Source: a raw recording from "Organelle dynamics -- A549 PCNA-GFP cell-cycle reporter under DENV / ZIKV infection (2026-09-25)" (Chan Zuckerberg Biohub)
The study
Live A549 human lung adenocarcinoma cells, endogenously tagged with PCNA-GFP, were left uninfected or infected with Dengue or Zika virus at MOI 5 (70,000 cells seeded per well) and imaged in 3D on the mantis label-free and light-sheet microscope. The collection holds 33 fields for each of the three conditions, one well per condition.

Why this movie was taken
It is one uninfected control field from well C2, for comparison with the infected wells. It was not chosen for what it shows and may be uneventful. Left: fluorescence, white = PCNA, a reporter of S-phase DNA replication foci. Right: label-free phase of the same field, one plane. There are 91 frames, 30 min apart, from 3 h to 48 h after the other wells were infected; this well received no virus. Scale 0.227 µm per pixel; no clock or scale bar is visible in the frames supplied. The fluorescence is a projection that may not span the whole cell depth, reduced in size, at fixed contrast with gamma 0.55; the brightest parts can saturate. Bleaching, drift and focus are uncorrected. No channel marks the nucleus or membrane separately. Fields of one well can overlap, so they are not independent replicates.

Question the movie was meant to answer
How do the PCNA signal, its pattern, and the cells' shape, number and behaviour vary over about 45 h without virus?

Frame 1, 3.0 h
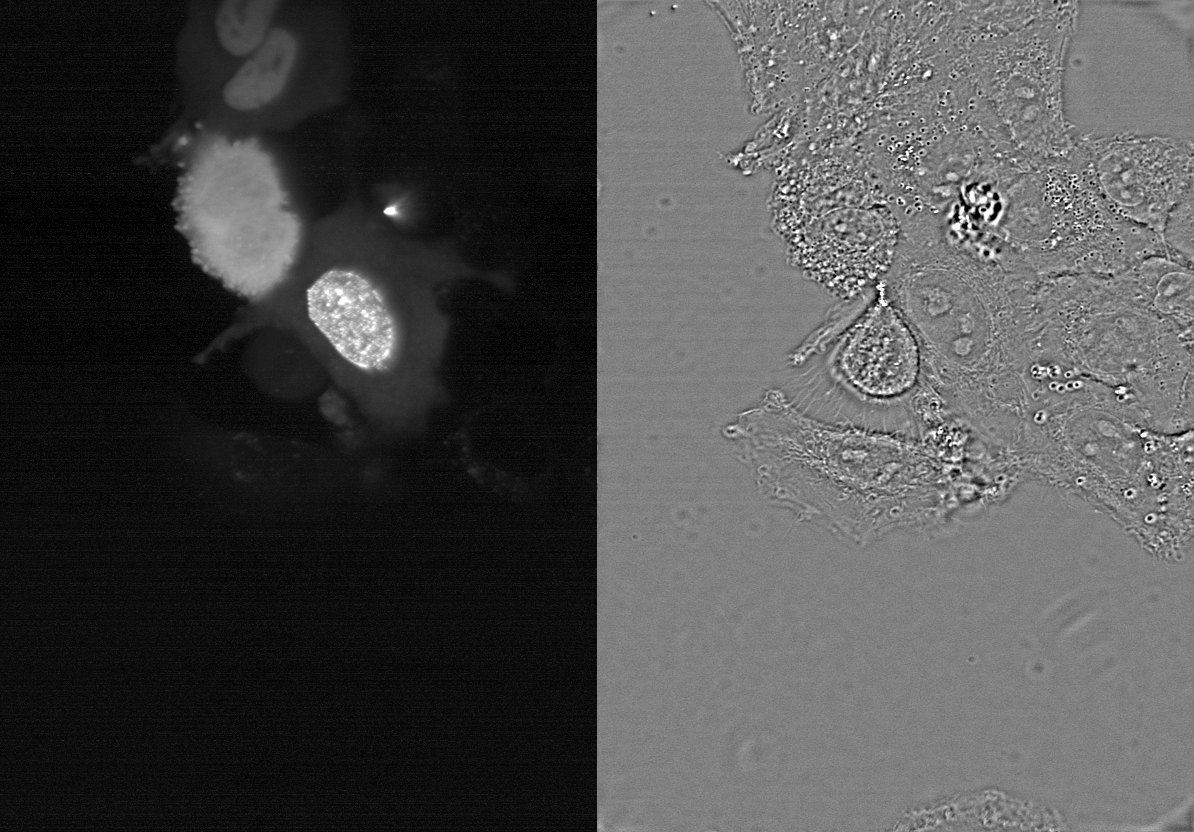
These A549 cells are an epithelial-like cancer line growing as a loose island beside bare substrate that they could spread or divide into. PCNA is the sliding clamp that holds DNA polymerases on the template. In known biology, it is diffuse in the nucleus in G1 and G2, gathers into replication foci in S phase, and spreads through the cell when the nuclear envelope breaks down in mitosis. Following this uninfected field gives a baseline for cycling, movement and death against which virus effects can be judged.

The cells are out of step. One nucleus, with two large nucleoli in phase, is packed with PCNA foci and is therefore replicating its DNA; foci along its rim as well as inside suggest mid S phase or later. Two nuclei above it hold smooth PCNA with darker nucleoli, so they are outside S phase, in G1 or G2. Between them, a compact, knobbly body has PCNA throughout, yet phase outlines a nucleus with a nucleolus inside it. It has therefore probably just left mitosis, with PCNA not yet back in the nucleus. Many other cells have nuclei in phase but almost no PCNA signal, so the reporter follows only a subset. A teardrop-shaped, PCNA-dim cell with no clear nucleus has pulled in, leaving retraction fibres; rounding for division is the likeliest reason, though poor attachment could look the same.

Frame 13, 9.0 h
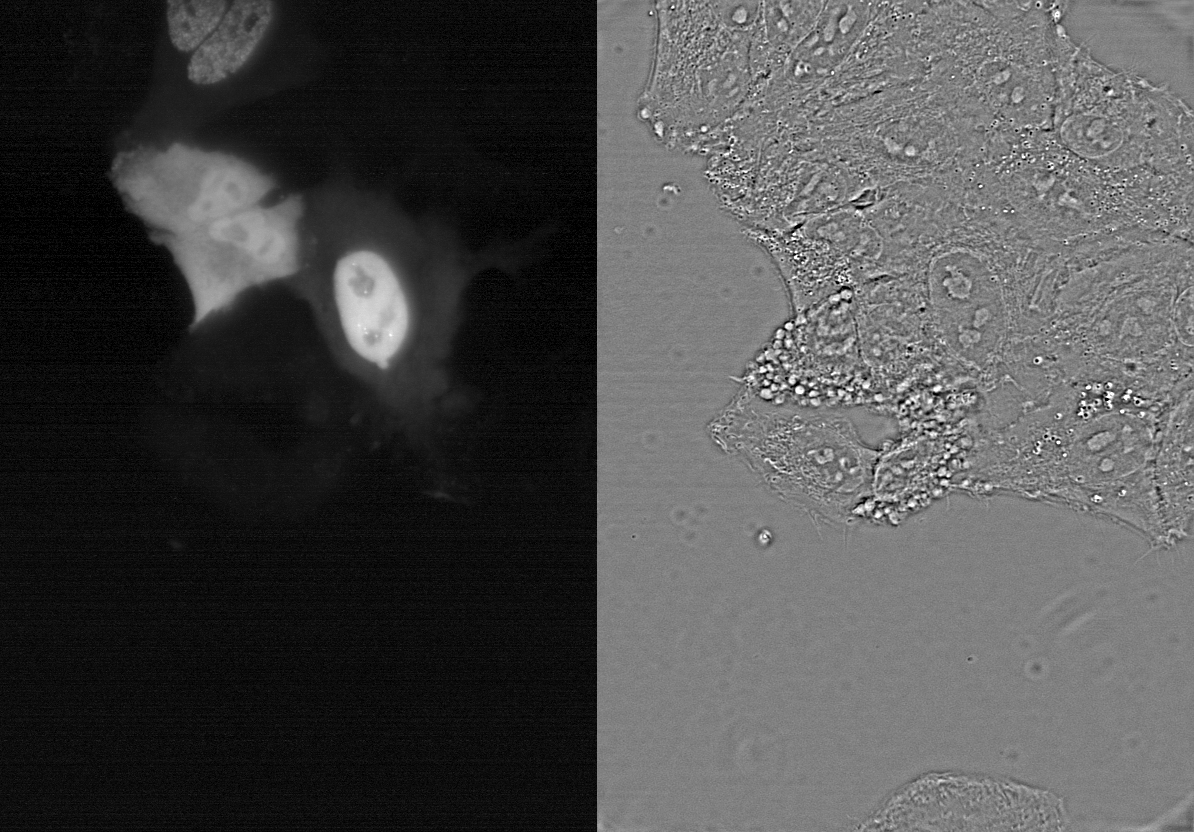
The replicating cell finishes S phase here. Its PCNA foci coarsen and thin out to fewer clumps by 7 h, as expected when polymerases move on to late-replicating heterochromatin. By 7.5 h PCNA is smooth around dark nucleoli, so most clamps have been unloaded and the cell has entered G2. The few remaining spots beside the nucleoli could be leftover replication or repair.

The two upper nuclei turn from smooth to speckled half an hour apart, at 4.5 and 5 h, which places them in G1 before and S phase now. Their near-synchrony suggests sisters or a binucleate cell.

The knobbly body shows a cleft from 3.5 h. Its two nuclei gain PCNA over the cytoplasm only from about 6.5–7.5 h, as expected for newborn daughters re-importing it in G1. A dimmer zone beside each nucleus lies over granular cytoplasm, probably where organelles exclude PCNA.

Two PCNA-dim cells divide. The teardrop becomes two blebbing daughters by 3.5 h, which spread within half an hour but keep bead-like blebs or vesicles for hours. The flat cell below rounds into a ball by 5.5 h and is two cells by 6 h, one of them beaded. Beads here are therefore a mark of recent division rather than sickness.

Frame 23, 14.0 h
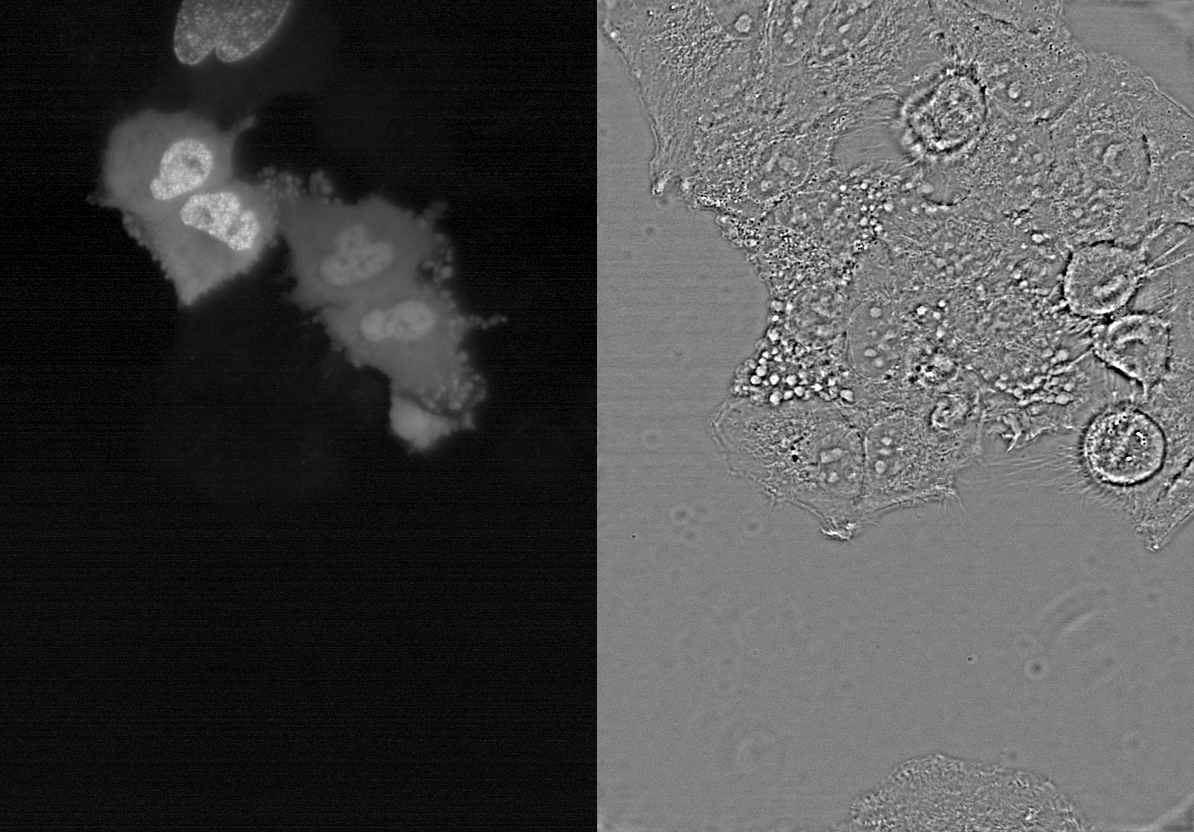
The former S-phase cell divides here, completing the sequence followed since 3 h. Its PCNA stays smooth, and the last spots beside the nucleoli fade by 12.5 h. The nuclear envelope breaks down between 12.5 and 13 h, so G2 lasted about 5 h, and PCNA fills a contracted cell still tethered by retraction fibres. Two blebbing daughters have separated by 13.5 h. By 14 h both have weakly labelled nuclei in respreading cytoplasm, so nuclear breakdown to early G1 took under 1.5 h and PCNA import began within half an hour of the split.

The older pair enters S phase almost together: foci appear as coarse patches in one nucleus at 11 h and in the other at 11.5 h, then become numerous and finer, and nuclear PCNA rises against the cytoplasm. Such timing fits sisters with a G1 of at least 8 h. The upper nuclei remain speckled, so they have been replicating for about 9 h.

PCNA-dim cells divide too. One contracts at 12 h and is two cells by 12.5 h; another, beside the labelled daughters, contracts at 13.5 h and is two by 14 h. A third pulls in at 13 h and is a ball with a central bar from 13.5 h, probably a metaphase plate, and a fourth is rounded at 14 h. Division, rather than loss of attachment, explains most rounding here.

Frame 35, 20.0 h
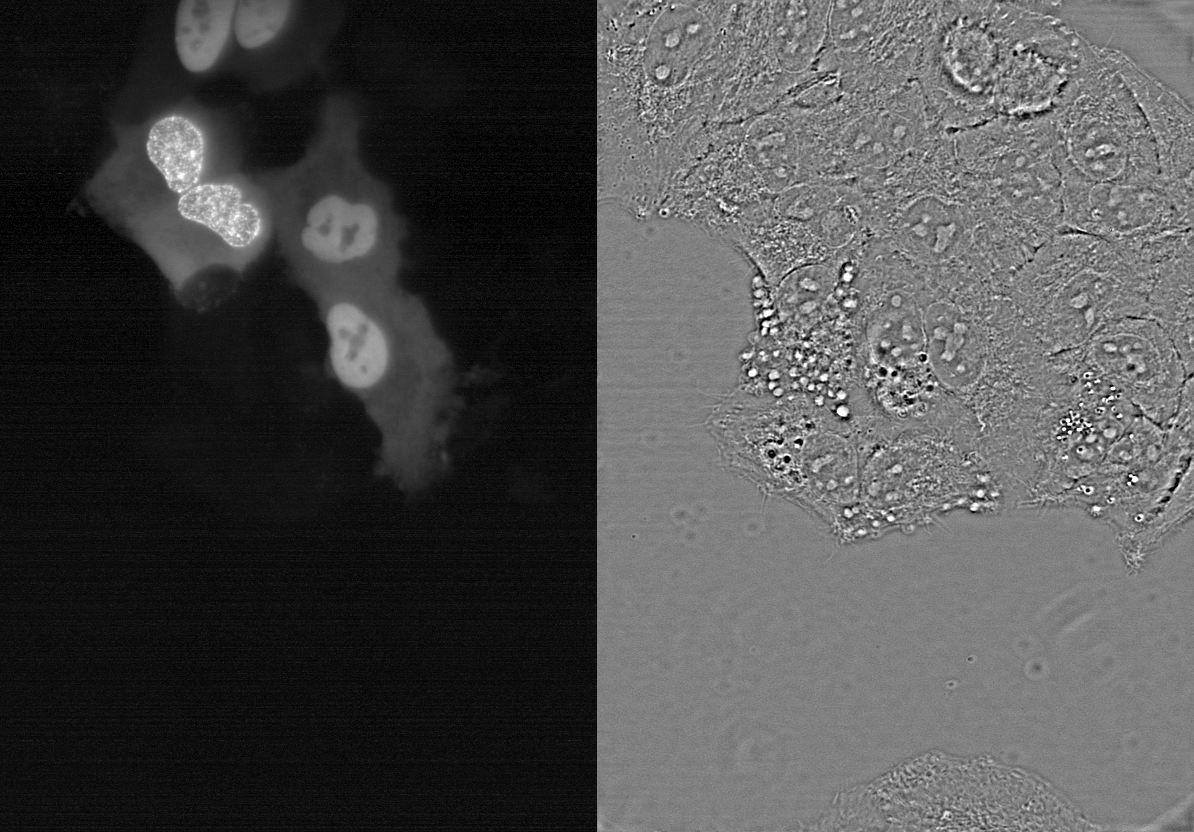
The two daughters born by 13.5 h settle into G1. Their blebs are mostly gone by 15 h, both spread and elongate, and their nuclei swell and accumulate PCNA while staying smooth around the nucleoli, probably through renewed nuclear import. Without foci 6 h later, they have not visibly begun replicating.

The older pair advances through S phase. From about 18 h, their foci become brighter and coarser and line the nuclear rim, consistent with polymerases moving into peripheral and other later-replicating chromatin.

The two overlapping upper nuclei reach late S together: their foci coarsen from about 17 h into bright clumps by 18.5 h, and by 19 h both nuclei are smooth and lie side by side. They therefore replicated for about 14 h and entered G2 within the same half hour.

Most of the PCNA-dim cells that rounded flatten by 15 h, but the probable metaphase cell stays spherical until 15.5 h, blebs at 16 h and respreads by 16.5 h. Some 2.5 h as a ball is long beside its neighbours' half hour or so, and no clear pair of daughters emerges, so it may have been delayed in mitosis or failed to divide. Another cell near the top is a ball at 19.5 h and two cells at 20 h, a new division. Vesicles and vacuoles persist in several cells, so they need no virus.

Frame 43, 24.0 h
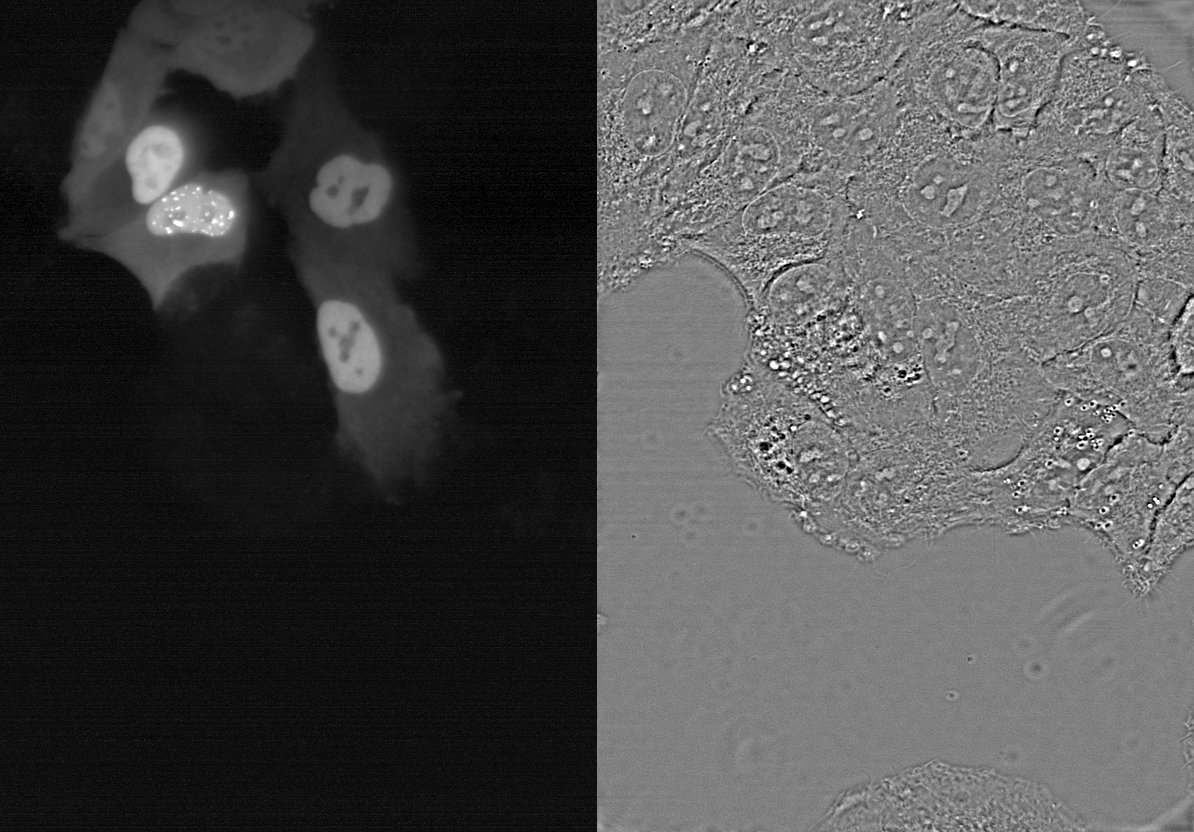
The older pair now completes S phase nearly in step. Their many PCNA foci give way to fewer, larger clumps by 23.5 h, consistent with late-replicating heterochromatin. By 24 h one sister is smooth while the other keeps scattered clumps. Foci first appeared at 11–11.5 h, so replication took roughly 13 h, and the final unloading of clamps can take under 30 min.

The two smooth upper nuclei were in G2: one has lost its PCNA boundary by 21.5 h and the other by 22 h, as two separate cells round up. They therefore belong to two cells, probably sisters, rather than one binucleate cell, with a G2 of about 2.5–3 h after a nearly shared S phase. The first has split into blebbing daughters by 22.5 h, and weakly labelled nuclei in spreading cytoplasm by 24 h mark daughters in early G1.

A PCNA-dim cell shows a metaphase plate at 21.5 h and has split by 22 h. The daughters born by 13.5 h remain without foci after more than 10 h, already longer than the roughly 8 h that the older pair spent visibly in G1.

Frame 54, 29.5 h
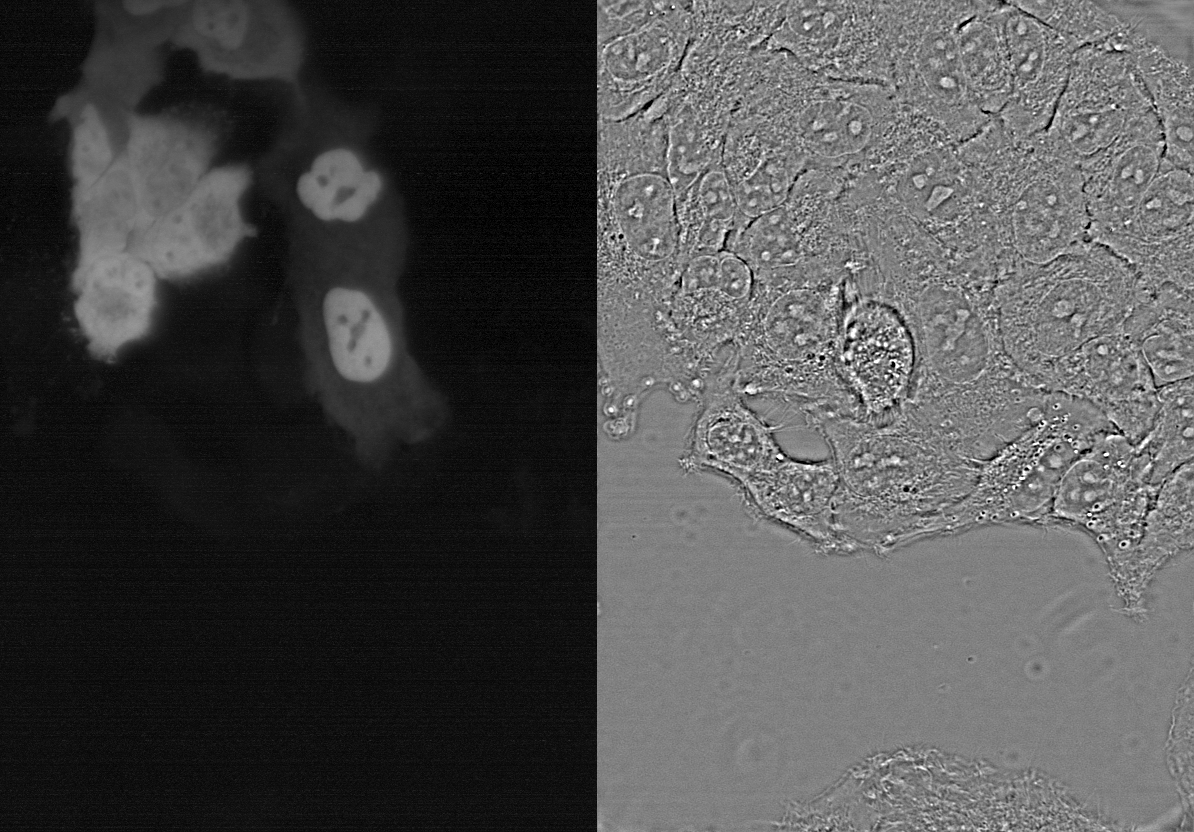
The older pair now finishes its cycle and becomes four daughters. The lagging sister loses its late-S clumps by 24.5 h and has rounded with PCNA spread through the cell by 25.5 h, a G2 of only about 1 h. The other, smooth since 24 h, still has a nucleus at 25.5 h yet is split by 26 h, so its G2 lasted about 1.5–2 h. Both are shorter than the 2.5–5 h seen in others; HeLa cells average about 2 h [PMC3447815]. If the pair was just born at 3 h, this is one complete cycle of roughly 23 h: about 8 h in G1, 13 h in S and a brief G2.

All four spread by 27 h. PCNA returns to the nuclei slowly and unevenly: in two daughters the nuclei stand out around dark nucleoli by 28.5–29.5 h, while in the other two they stay no brighter than the cytoplasm. Round dim zones beside the brighter nuclei lie over granular cytoplasm, so they are probably organelle-rich regions that exclude PCNA. The daughters born by 13.5 h still lack foci after some 16 h, so cycle lengths vary, or they have paused in G1.

A PCNA-dim edge cell divides too: it is a ball at 28 h, two cells at 28.5 h, and respread by 29.5 h. A vacuolated neighbour is rounding, perhaps for mitosis or in distress.

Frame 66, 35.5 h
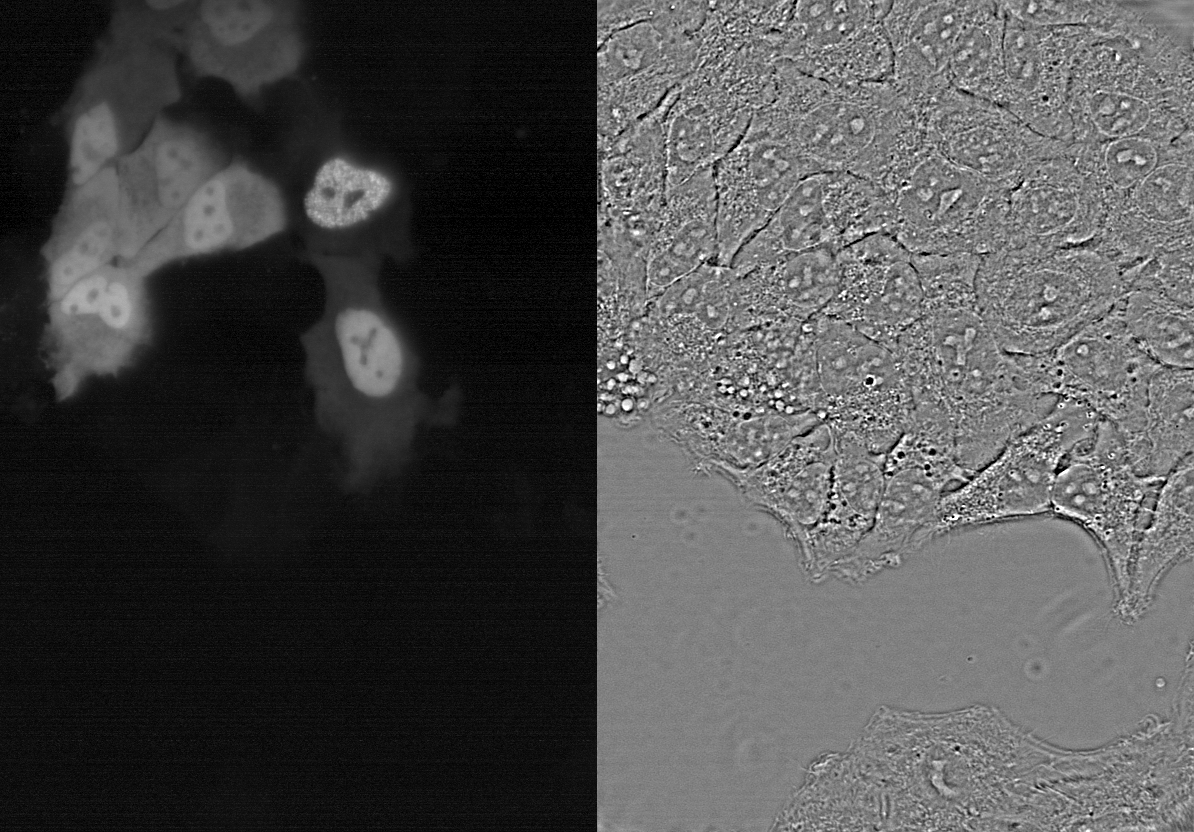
The two sisters born by 13.5 h now part ways. The upper one is smooth at 31.5 h and densely patched with bright PCNA foci at 32 h, so it starts replicating about 18.5 h after birth; the patches then become finer and more even, as they did when the older pair entered S phase. Its sister stays smooth through 35.5 h. A shared birth therefore does not guarantee a shared S-phase entry; unequal inheritance of cyclins, p21 or damage could explain the split, but nothing here tests that.

The four daughters born by 26 h keep concentrating PCNA in their nuclei, and by 35.5 h all four stand out from the cytoplasm with dark nucleoli. This supports gradual re-import or new synthesis. None shows foci after about 9.5 h, already longer than the roughly 8 h G1 inferred for their mothers.

The rounding vacuolated neighbour was dividing rather than dying: it is rounded at 29.5 h, two blebbing cells at 30 h and a spreading, beaded pair at 30.5 h. Two more PCNA-dim cells beside it are balls at 30.5 h and each is two cells at 31 h, so three neighbours divide within about an hour. All flatten by 32.5 h, leaving beads. A further cell at the field edge rounds at 34 h and respreads covered in large beads by 35 h, probably another division.

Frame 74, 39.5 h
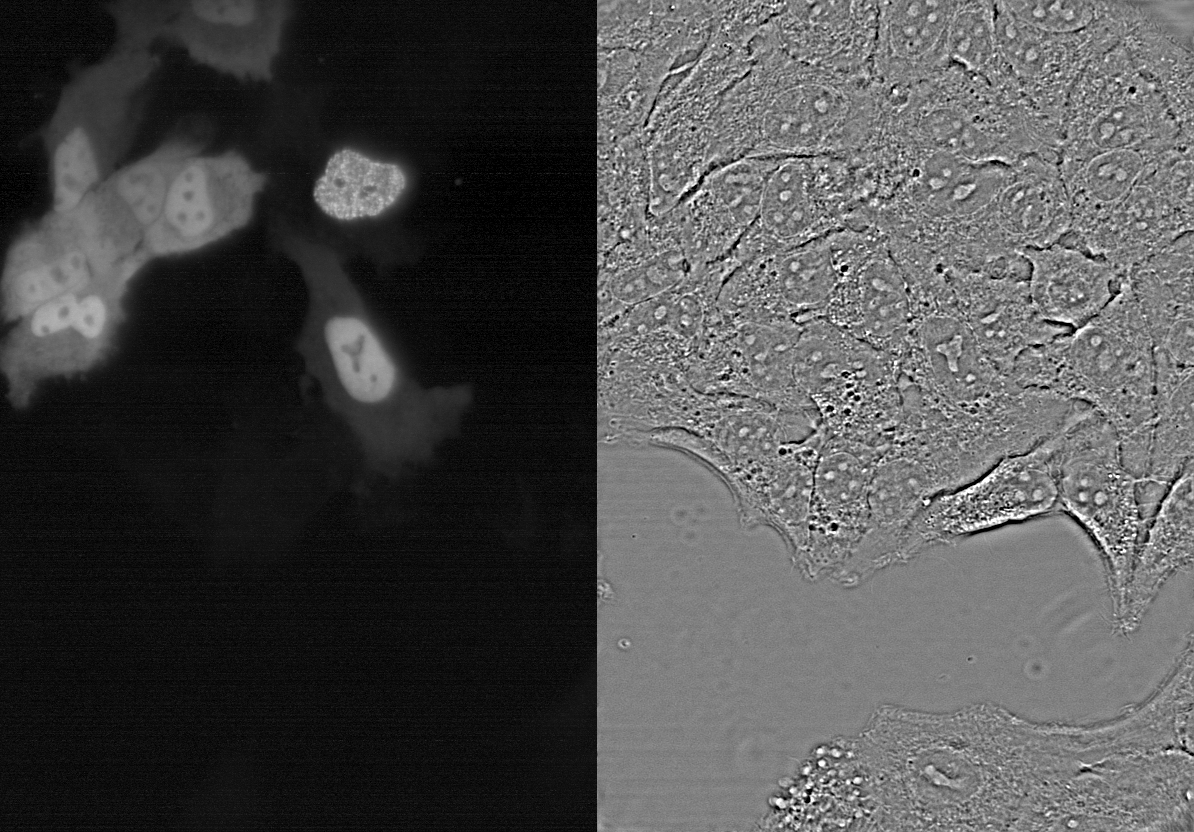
The two sisters born by 13.5 h drift further apart in the cycle. The upper one is still replicating 7–8 h after its foci appeared: PCNA remains finely speckled throughout the nucleus, without the few coarse clumps that marked late S in other cells. Its sister stays smooth about 26 h after birth, longer than the whole cycle inferred for the older pair. It keeps abundant nuclear PCNA and continues reshaping its cytoplasm, so it is probably in a prolonged G1 or a pause rather than dying; PCNA alone cannot separate these.

The four daughters born by 26 h also remain without foci after some 13.5 h, although they keep shifting together toward the side of the island. Slower G1 as the colony fills, light stress or ordinary variation could explain this.

PCNA-dim cells still cycle. One rounds within the sheet at 36.5 h, is two cells at 37 h, and both have flattened by 37.5 h, so it divided inside a crowded layer. On the opposite patch a cell rounds into a ball with retraction fibres at 38.5 h, is contracted at 39 h, and respreads covered in bright beads by 39.5 h. This matches the post-mitotic blebbing seen elsewhere, so it probably divided, though no second daughter is in view.

